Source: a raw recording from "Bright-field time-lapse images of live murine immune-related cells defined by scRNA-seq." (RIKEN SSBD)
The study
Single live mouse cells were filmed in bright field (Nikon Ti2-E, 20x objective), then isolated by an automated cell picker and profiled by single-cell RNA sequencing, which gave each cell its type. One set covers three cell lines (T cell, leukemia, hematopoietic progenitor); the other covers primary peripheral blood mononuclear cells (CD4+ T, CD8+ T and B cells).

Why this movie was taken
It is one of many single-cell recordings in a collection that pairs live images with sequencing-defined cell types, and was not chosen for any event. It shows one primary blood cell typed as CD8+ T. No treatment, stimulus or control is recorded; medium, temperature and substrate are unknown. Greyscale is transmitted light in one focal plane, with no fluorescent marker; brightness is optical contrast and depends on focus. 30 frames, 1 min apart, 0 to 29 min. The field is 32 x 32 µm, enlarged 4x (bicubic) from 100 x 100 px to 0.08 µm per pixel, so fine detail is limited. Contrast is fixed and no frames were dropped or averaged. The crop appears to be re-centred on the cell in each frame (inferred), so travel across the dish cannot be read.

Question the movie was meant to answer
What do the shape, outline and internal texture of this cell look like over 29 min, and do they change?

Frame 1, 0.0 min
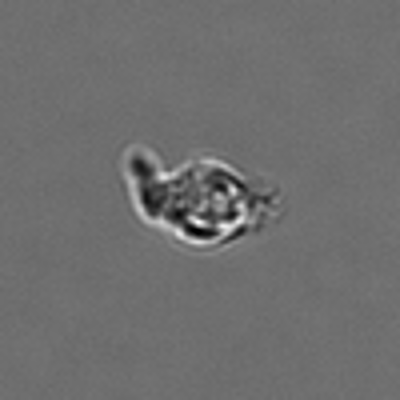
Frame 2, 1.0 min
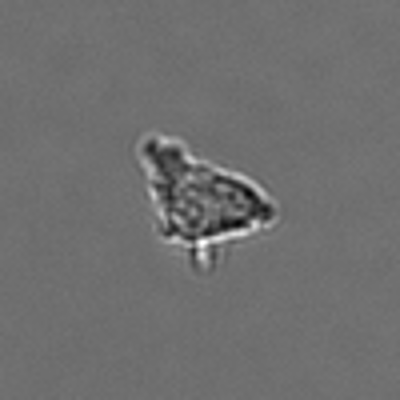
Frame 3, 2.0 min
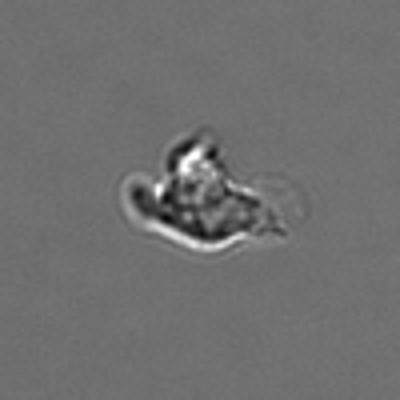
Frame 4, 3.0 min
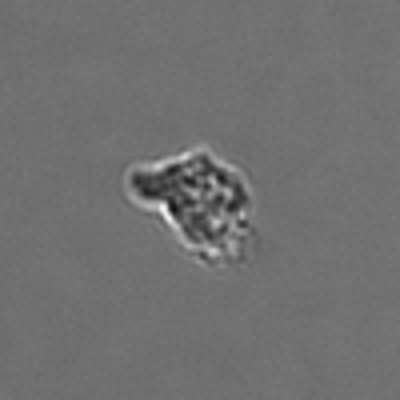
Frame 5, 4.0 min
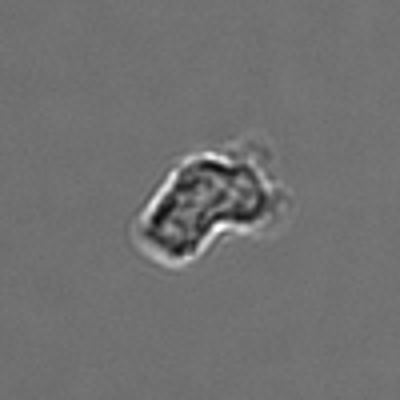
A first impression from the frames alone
Sustained fast crawling by a primary blood CD8+ T cell with no recorded stimulus. Seen: the cell is polarised from the first frame and, by the earlier step estimates, covers about 220 µm in 29 min. Its median is 7-8 µm/min with single steps up to about 16 µm. Established: resting, unattached blood T cells are usually close to round and move little without chemokine or an adhesive surface. The notes say other CD8+ T cells in this collection stayed round. Inference: this cell may belong to a primed, effector/memory or otherwise pre-activated subset, may have met an adhesive patch, or may be paired with the wrong sequencing type. The paired transcriptome makes this testable.

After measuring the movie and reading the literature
A blood T cell crawls without a recorded trigger
One mouse CD8+ T cell from blood changes shape and travels about 220 µm in 29 minutes with no recorded stimulus, probably under its own power, but similar T-cell movement is already described and two round cells of this dataset travel just as far without visible crawling.

In 1 movie, a blood CD8+ T cell travels 218 µm in 29 minutes, 167 µm net, median 7.5 µm/min. The crop follows the cell, so I measured travel from the faint background that slides past it; registration is clear and consistent in 27 of 28 triplets. The first reader's numbers stand.

Three needed tests could not be run: drift from a neighbour on the same plate, adhesion, and the transcriptome. A fourth, whether the background belongs to camera or dish, was inconclusive. Stage motion or flow is therefore not strictly excluded.

Speed alone does not show crawling. Of 5 other movies, 2 show round cells moving at 10.2 and 6.2 µm/min along smooth paths; drift is the natural, unproven reading. One CD8+ cell is still, and a B cell deforms in place.

The best evidence for self-propulsion is orientation. The cell's long axis at the end of a step lies 14° from its motion, lower than all 28 time-shifted controls; removing the drift estimated from its rounded phase leaves 22°, still 0 of 28. CD8+ plate8_64 gives 17°, 0 of 28. The other 4 movies, measured the same way, stay within their nulls.

Several measurements are weaker or contrary. Measured at the start of a step the angle is 22-25° (1 of 28). If the entire mean velocity is treated as drift, alignment vanishes here and in plate8_64. Slowing with rounding looked persuasive (-0.47), but without one five-frame rounded episode it is -0.20 (p=0.34), and a round drifter and the B cell give similar raw values. Aspect ratio does not predict speed, three of seven slow steps occur when the cell is not round, and I could not establish which end leads.

I infer active amoeboid locomotion, about 80% likely, interrupted at least once by rounding, for this cell; plate8_64 probably does the same. I claim nothing about CD8+ cells generally: 2 of 4, one per plate.

The cause is untested. 'No stimulus recorded' is not 'no stimulus', since medium and substrate are unknown. I found no source paper. The nearest work I opened, PMC10562802, reports naive human T cells crawling at about 14 and swimming at about 6 µm/min, with serum polarising 12-21%. PMC3608537 remarks, unpublished, that memory T cells are more dynamic without chemokine. Both causes are plausible; mispairing has no positive support.

This is a confirmed, ordinary case of T-cell motility. Its use is a caution: ranking the collection by speed would place a round drifter above this crawler, so plate drift from uncropped fields is needed before any transcriptome comparison.

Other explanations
1. Passive drift or convection as the main motion, plus shape change (about 12%). For: two round cells travel 277 and 169 µm net; alignment lost after mean subtraction. Against: background-frame alignment 0 of 28; turns; in the rounded phase only about 1.7 µm/min, though a cell adhering while round would hide drift.
2. Stage motion or registration artefact (about 5%). For: reference may be camera-fixed (unresolved). Against: 0.2 µm/min in plate5_74, on another plate; closure 27 of 28.
Causes, if active (all inferred, untested): 3. ordinary response to serum, chemokine or surface ligand, about 45% (serum polarises 12-21% of naive T cells, PMC10562802). 4. Effector/memory or primed subset, about 40% (unpublished remark in PMC3608537). 5. Wrong image-sequence pairing or non-T cell, about 5-10%; no positive evidence.

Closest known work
PMC10562802 (opened in passages), nearest: human naive CD4+ T cells, bright field, 1-min speeds. Same: polarised migration with intermittent adhesion; adherent crawling 14.2 µm/min and non-adherent swimming 6.2 µm/min, which bracket this cell; 10% serum polarises 12 ± 7%, serum gradients 21 ± 6%. Differs: human CD4+, stimulus added deliberately, drift controlled.
PMC3608537 (opened in passages): motile and non-motile T cells, mouse and human; motile ones polarised; remarks as unpublished that memory T cells are more dynamic than naive even without chemokine. Differs: selected by SDF-1α and cultured.
PMC4755752 (abstract only) and PMC2276041 (abstract only): LPA-induced motility; general amoeboid T-cell programme.
Left as new: only a further instance, in a mouse blood CD8+ cell with a paired transcriptome that nobody has yet compared here.

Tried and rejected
Crop position as a track: rejected, the crop follows the cell. Speed as proof of crawling: rejected, a round drifter is faster. Speed-roundness correlation as proof: rejected, one episode and not specific. Dark-bulb front/rear polarity: not beyond the null. Camera-fixed versus dish-fixed background by cross-movie registration: null-level scores 17-22. Speck tracking in plate6_58 to separate flow from stage motion: too many false detections. Gain-4 view saturated. Final search on memory versus naive motility not run, limit reached.
Processing: the re-centred crop hides travel but cannot create the background shifts; 4x enlargement was undone before measuring; no projection or averaging. Centroid jitter from shape change adds to each step, but the deforming B cell, with the same jitter, has net 2 µm and no alignment. One-minute sampling misses faster turns, so the path is a lower bound.

